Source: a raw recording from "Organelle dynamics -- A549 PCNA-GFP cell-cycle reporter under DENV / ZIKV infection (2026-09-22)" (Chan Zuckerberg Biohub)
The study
A549 human lung adenocarcinoma cells, endogenously tagged with PCNA-GFP, were left uninfected (well C2) or infected with dengue (C3) or Zika virus (C4) at MOI 5, and imaged live in 3D on a correlative label-free and light-sheet microscope. Each condition has 28 fields; 70,000 cells were seeded per well.

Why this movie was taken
It is one dengue field (well C3) of a collection made to follow cell-cycle state and cell behaviour during infection; nobody chose it for what it shows. Left: PCNA-GFP fluorescence (white), a reporter of DNA replication foci in S phase. Right: label-free phase of the same field, one plane. No channel reports which cells are infected. 0.227 µm per pixel; 91 frames, 30 min apart, from 3 h to 48 h after infection, so the virus was added before the first frame. Fluorescence is a projection that may not span the cells' whole depth, shown at fixed contrast with gamma 0.55; the brightest parts can saturate. Bleaching, drift and focus are uncorrected. Fields of one well can overlap, so they are not independent replicates.

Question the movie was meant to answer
How do PCNA signal, cell division, and cell shape and survival behave over time in a dengue-exposed culture, and does this differ from uninfected or Zika-exposed cells?

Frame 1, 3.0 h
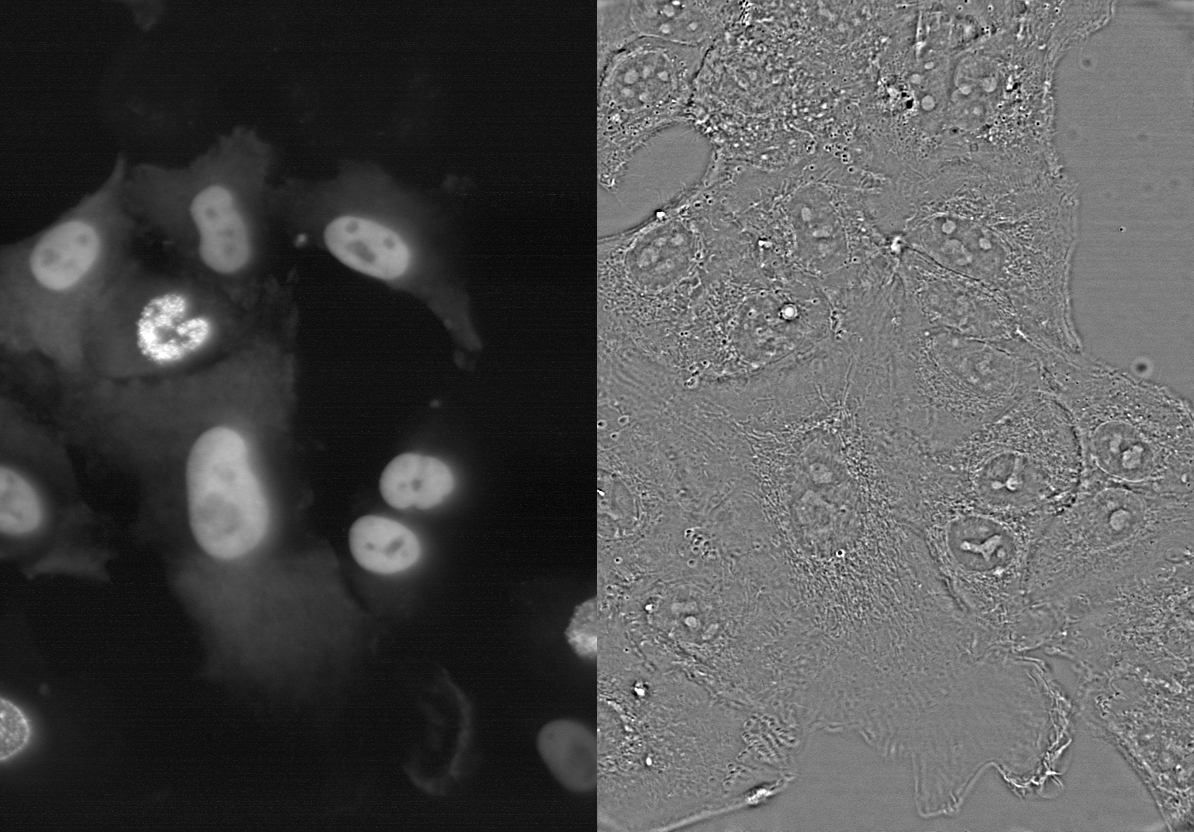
These are A549 lung adenocarcinoma cells, spread as a flat sheet with free edges, three hours after dengue virus was added. PCNA is the ring-shaped clamp that tethers DNA polymerases to their template. Outside S phase it is spread through the nucleoplasm and largely excluded from nucleoli; during replication it gathers at foci whose pattern shifts as different chromatin is copied. Dengue, an RNA virus, copies its genome on remodelled ER membranes in the cytoplasm, so any effect on PCNA would be indirect, through cell-cycle control, stress or death. At MOI 5 most cells probably met virus, but nothing here marks who is infected, and at 3 h little viral product is expected.

The culture is asynchronous. One indented nucleus is packed with intense, partly saturated PCNA foci, so it is in S phase; nuclei cut by the left and right edges also look punctate. Most others hold smooth PCNA with dark nucleoli, fitting G1 or G2. Two small adjacent nuclei are probably recent sisters in G1, while the very large nucleus in the broadly spread central cell may be G2 or polyploid. Several cells with clear nuclei in phase show no PCNA-GFP, so the reporter covers only part of the population. No cell is rounded in mitosis or visibly dying.

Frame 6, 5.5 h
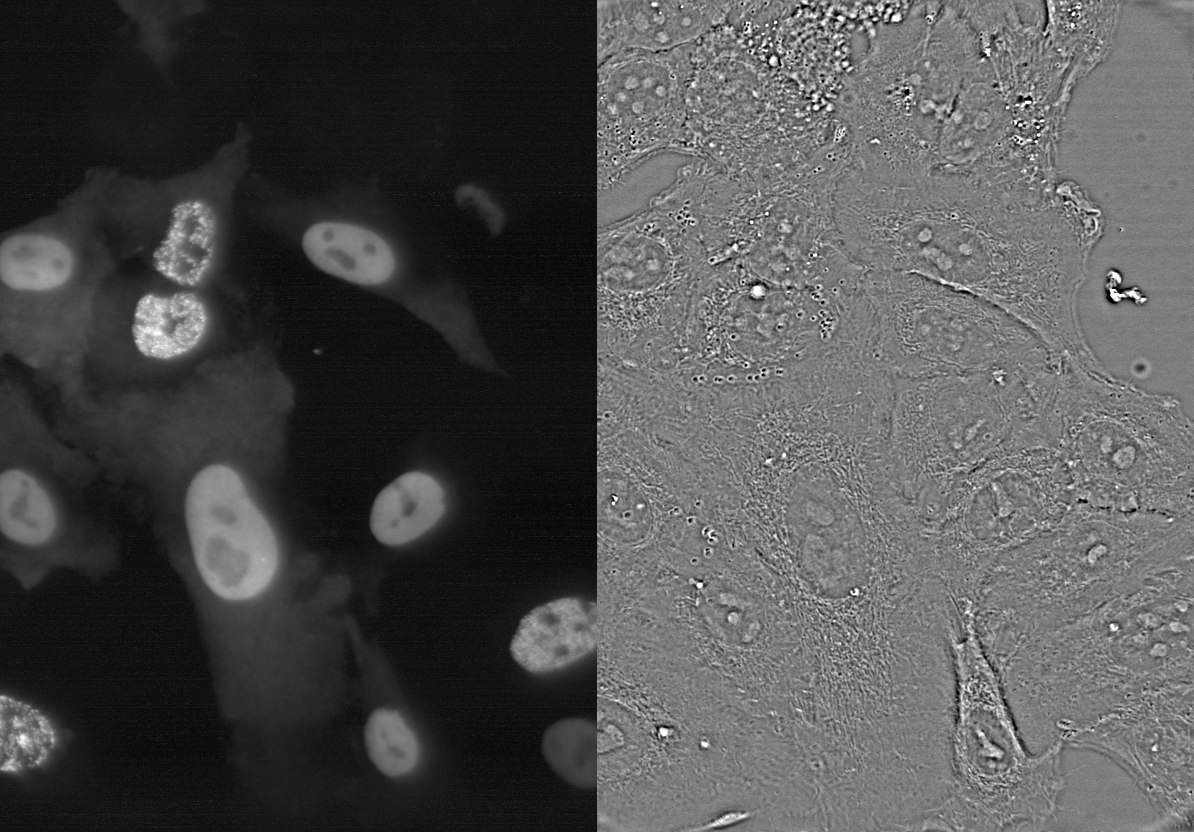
A second cell has entered S phase. PCNA in the elongated nucleus beside the cell that was already replicating stays smooth through 4.5 h, then gathers into many foci by 5.0 h. Such a switch within one 30-minute step fits origin firing loading PCNA onto DNA, and it suggests the cell had been in G1. Its neighbour keeps its foci throughout, as expected of an S phase lasting hours, and the foci at the lower-left edge become coarser, probably as replication moves to other chromatin.

The two presumed sisters stay smooth, still compatible with G1, but they part: the lower one migrates about three nuclear lengths away and becomes spindle-shaped with a trailing tail. The large central cell spreads its lamella into the open space below it, keeping smooth PCNA.

At the top edge, a reporter-negative cell is rounded on radiating fibres at 5.0 h and by 5.5 h is spreading back over its neighbours with a finely blebbed surface. This is probably a mitosis cut by the field edge, although its chromosomes are not seen. Replication and motility evidently continue after virus exposure; nothing here identifies an infection effect.

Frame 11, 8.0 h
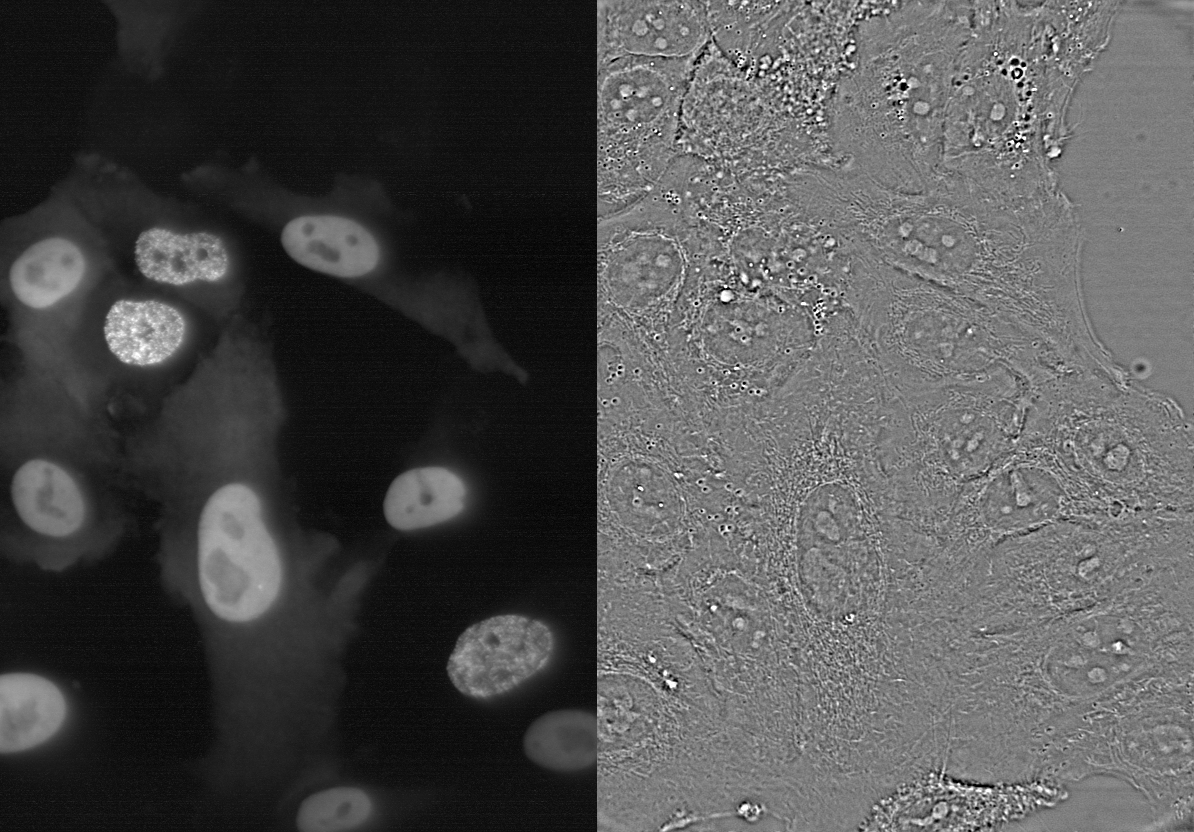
The cell at the lower-left edge finishes replicating its genome. Its PCNA foci are large and intense at 6.0 h, then give way to an almost smooth, bright nucleoplasm by 6.5 h that stays smooth. This fits late-S replication of heterochromatin followed by PCNA unloading and entry into G2, and supports reading its earlier coarsening as progress through S phase. The two adjacent upper cells and the one near the right edge keep their foci, so they are still in S phase. The large central nucleus stays smooth apart from a persistent tiny focus, perhaps residual replication or repair.

The spindle-shaped presumed sister keeps crawling away. Its tail stretches into a thin strand by 7.0 h, is mostly gone at 7.5 h, probably through adhesion release and contraction, and the cell then spreads broadly at the lower edge. Neighbouring cells also close the small gap at upper left.

No cell divides or clearly dies, and S-phase completion shows no obvious block after virus exposure.

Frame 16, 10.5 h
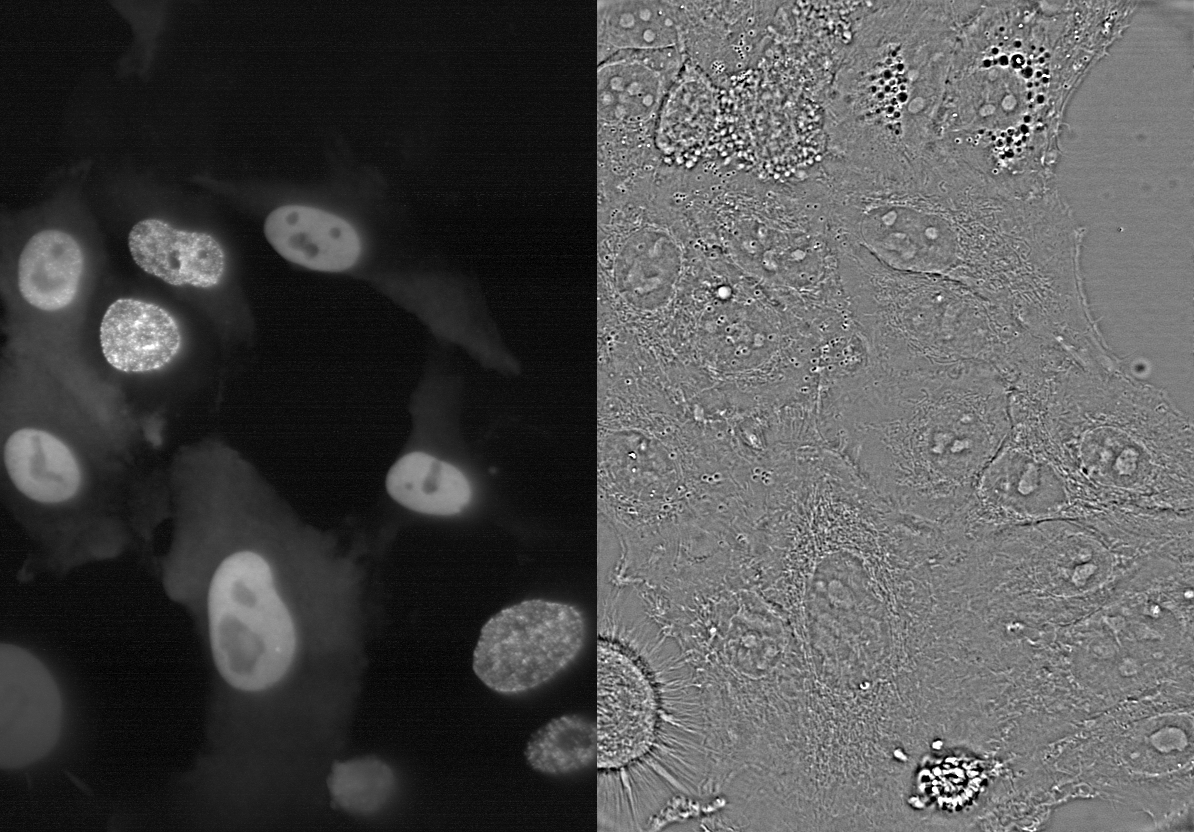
The culture is dividing, replicating and losing a cell at once. The lower-left cell, which became smooth at 6.5 h, enters mitosis: by 10.0 h its PCNA has dimmed and spread through a large rounded body, as expected after nuclear-envelope breakdown, while retraction fibres keep it tethered to the substrate. Its roughly 3.5 h gap supports the earlier G2 reading. At the top, a reporter-negative cell rounds at 8.5 h and is two blebby daughters by 9.0 h.

The migrating presumed sister dies. It retracts from 8.5 h, then by 10.0 h collapses into a blebbing, refractile body with fragmented PCNA signal, probably apoptosis. Infection, stress or background death could each explain it.

The nucleus at the lower-right edge gathers foci at 10.0 h, so it has entered S phase. The two upper replicating nuclei gain coarser bright patches, probably moving to later-replicating chromatin. The large central cell withdraws its upper protrusion as its nucleus shifts downward, without changing cell-cycle state.

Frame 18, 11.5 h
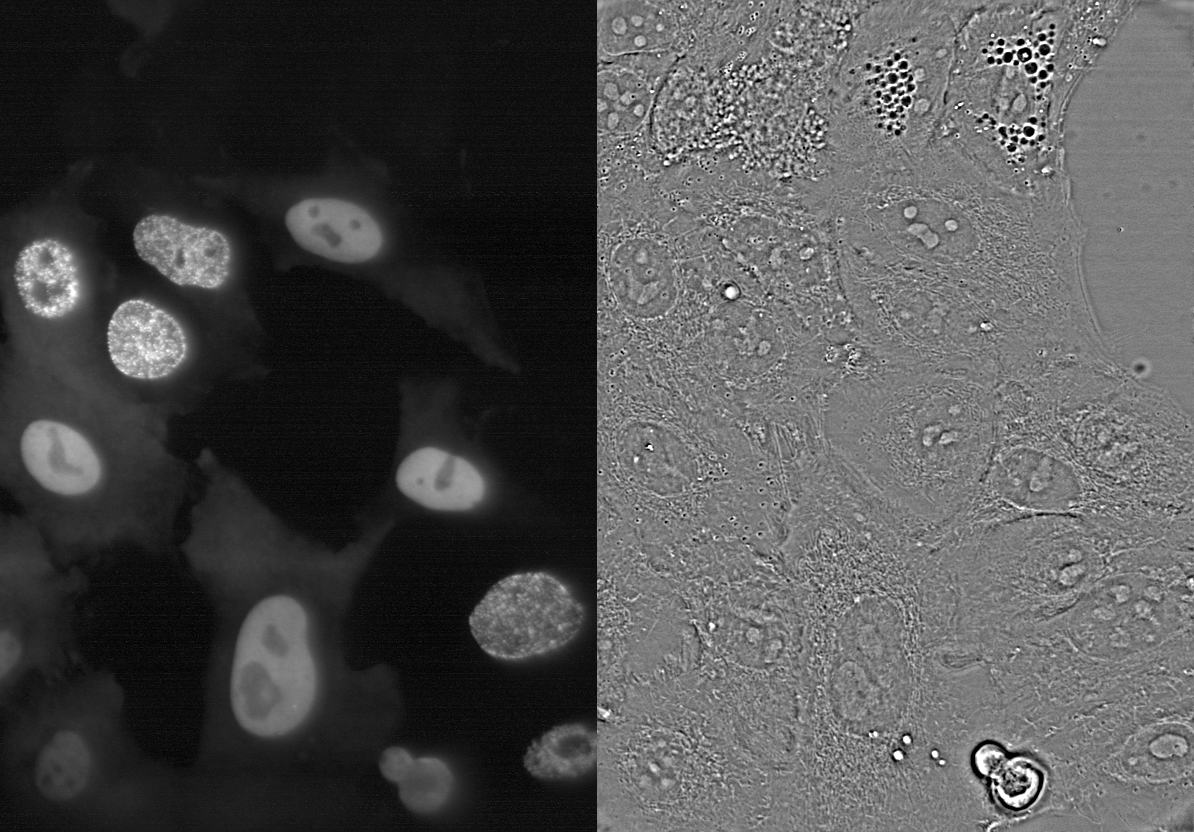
The lower-left mitosis completes and both daughters return to interphase. The rounded mother at 10.5 h is replaced by 11.0 h by respreading cells, and by 11.5 h PCNA is concentrated in two small, dim, smooth nuclei, one cut by the left edge. This fits envelope reassembly and nuclear import of PCNA in early G1. So this cell passed from S phase through division without a visible block, though its infection status is unknown.

The uppermost left nucleus, nearly smooth at 10.5 h, shows bright PCNA foci around its nucleoli and periphery at 11.0 and 11.5 h. It has probably entered S phase, although a fine early-S pattern may have gone unresolved beforehand.

The dying cell changes from many blebs to two smooth, swollen bodies holding diffuse PCNA, as expected of advanced apoptosis, perhaps with failing volume control. In two reporter-negative cells at the top, vesicles enlarge, probably fluid vacuoles; focus could contribute. The large central cell keeps retracting its upper lamella into taut processes.

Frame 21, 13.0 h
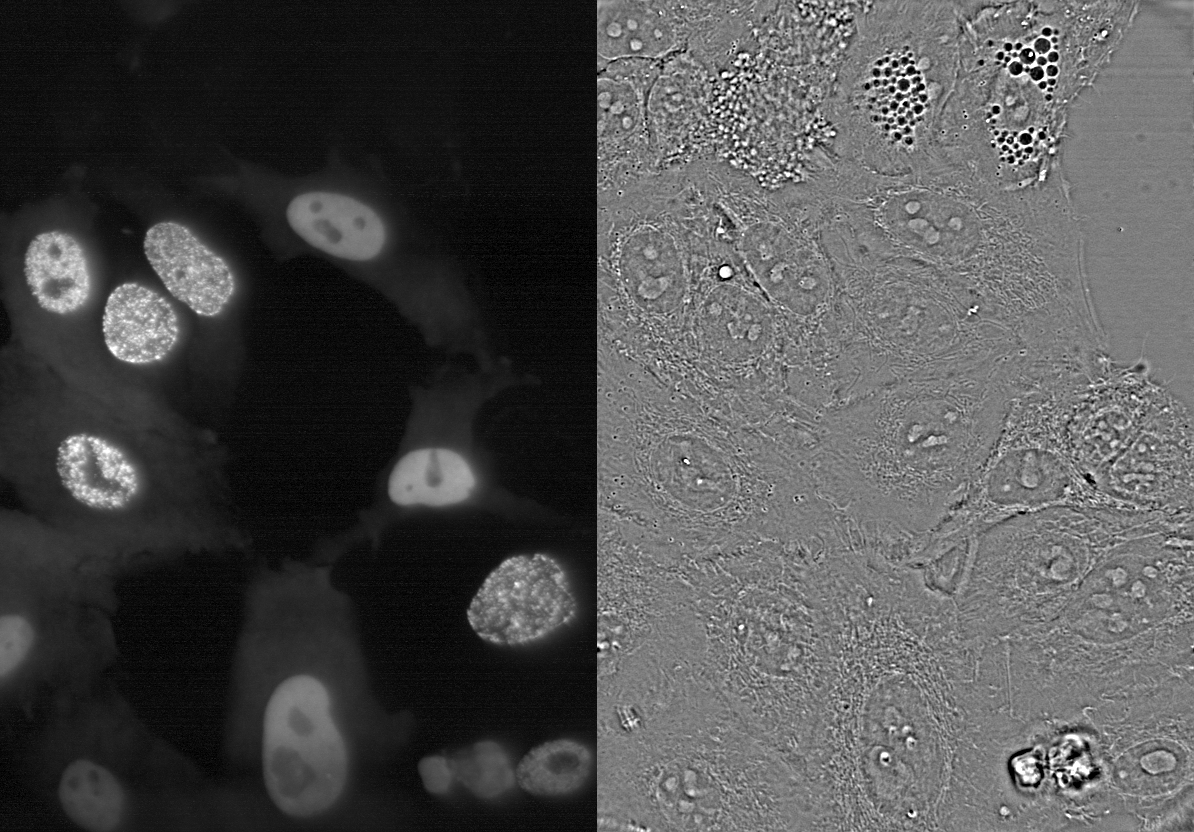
The culture keeps replicating and dividing nine to ten hours after the first frame. The nucleus at mid-left enters S phase: its PCNA is smooth at 12.0 h and packed into intense foci around its nucleoli by 12.5 h, another abrupt switch that fits clamp loading at newly fired origins. In the replicating nucleus near the right edge, foci become fewer and coarser, probably marking later-replicating chromatin. The upper three nuclei remain in S phase.

A reporter-negative cell on the right divides quickly: it is flat at 11.5 h, rounded with a central chromosome plate at 12.0 h, split in two by 12.5 h, and respreading with nuclei at 13.0 h. The earlier lower-left daughters keep smooth PCNA in enlarging nuclei, as expected in G1.

The dying cell's smooth swollen bodies collapse into rough debris by 13.0 h, probably secondary necrosis, though some PCNA signal remains. The large central cell crawls downward, withdrawing its lamella while its left neighbour spreads toward the vacated area.

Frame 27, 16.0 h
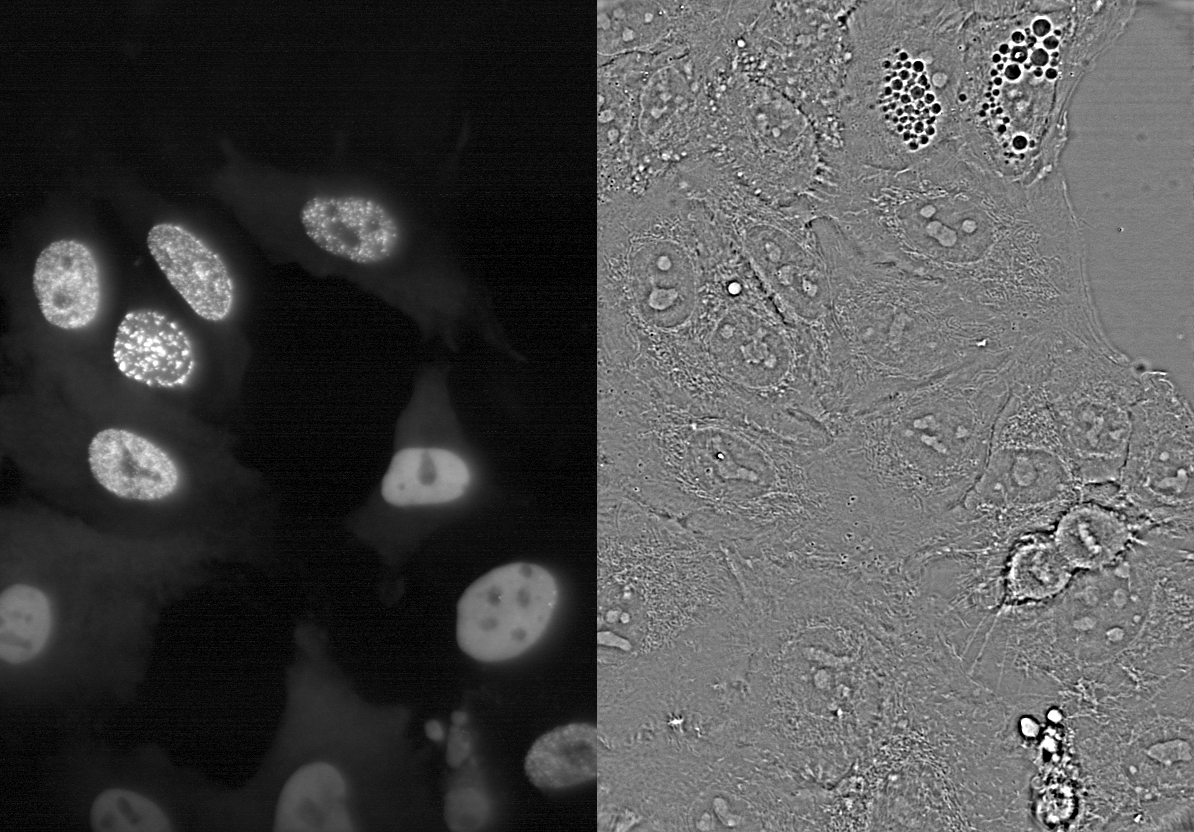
Replication is finishing in one cell while it begins in another. In the large nucleus near the right edge, PCNA condenses into a few bright foci by 15.5 h, then is smooth with dark nucleoli at 16.0 h, as expected of late heterochromatin replication, clamp unloading and entry into G2. The round nucleus in the upper-left group develops similarly coarse foci, so it is probably in late S. Its elongated neighbour, which began at about 5 h, is still replicating after 11 h. That is not unusually long here, since cells followed in uninfected fields of this experiment take about 12 to 17 h. The topmost nucleus, smooth through 15.5 h, gains foci at 16.0 h, fitting S-phase entry.

A reporter-negative cell on the right retracts at 15.5 h and is two joined, rounded bodies at 16.0 h, probably late mitosis. At the top, the two reporter-negative daughters born at 9.0 h finally lose their blebbed, granular surface and flatten, so that each shows an interphase nucleus by 15.5–16.0 h; that granularity was slow post-mitotic respreading, not death. The large central cell crawls downward, narrowing its tail.

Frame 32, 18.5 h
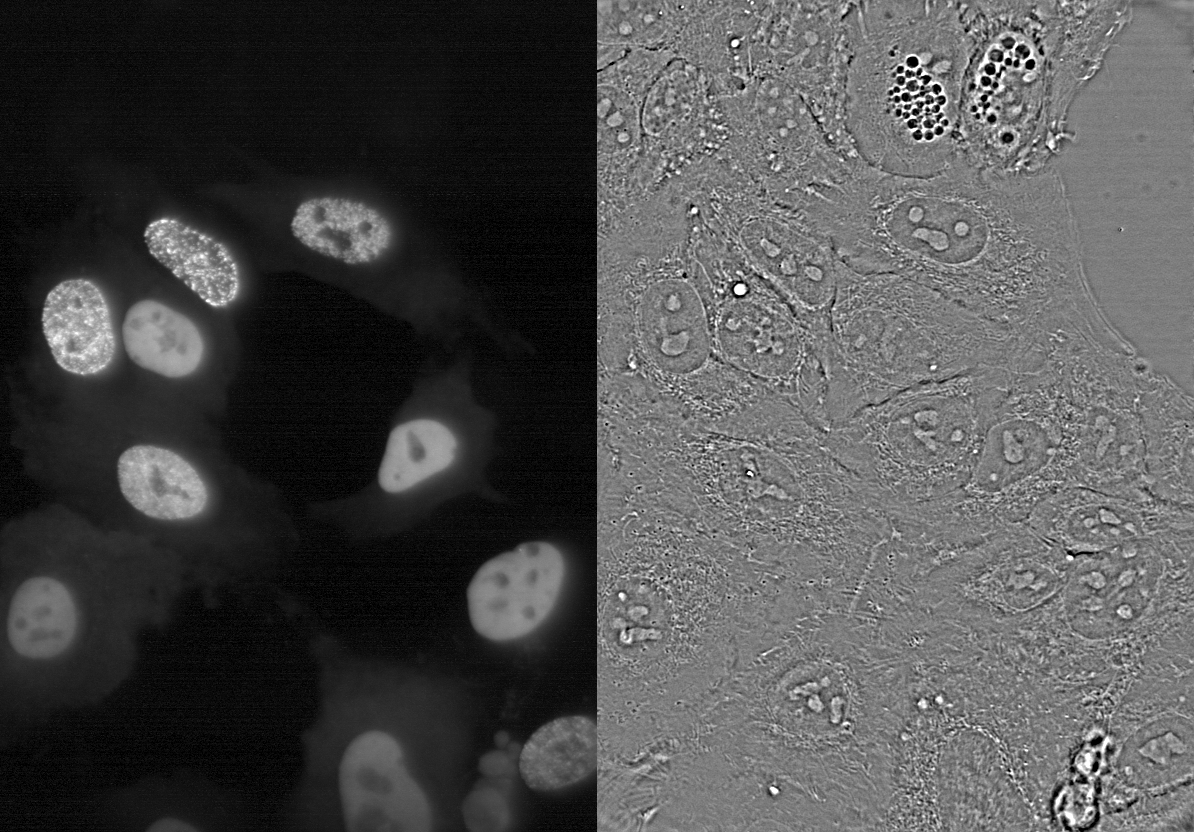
Another cell finishes copying its genome. In the round nucleus of the upper-left group, PCNA gathers into fewer, larger foci by 16.5 h, then is smooth with dark nucleoli from 17.0 h onward. This confirms the earlier late-S reading: the last heterochromatin is replicated, the clamps unload, and the cell enters G2. If this is the cell already replicating at 3 h, its S phase lasted at least 13 h.

Its elongated neighbour, about 13 h into S phase, gains sharper foci, many at the nuclear rim, probably as replication moves to peripheral heterochromatin. The left nucleus also becomes more coarsely punctate. Both are advancing, so neither looks arrested, though slowing cannot be judged without uninfected cells. The topmost nucleus keeps its foci, supporting S-phase entry at 16.0 h.

The paired reporter-negative bodies on the right flatten by 16.5 h into two interphase daughters, confirming late mitosis. In the right-hand vacuolated cell, the largest vacuoles shrink as the cell compacts, perhaps through fluid release. No new cell clearly dies.

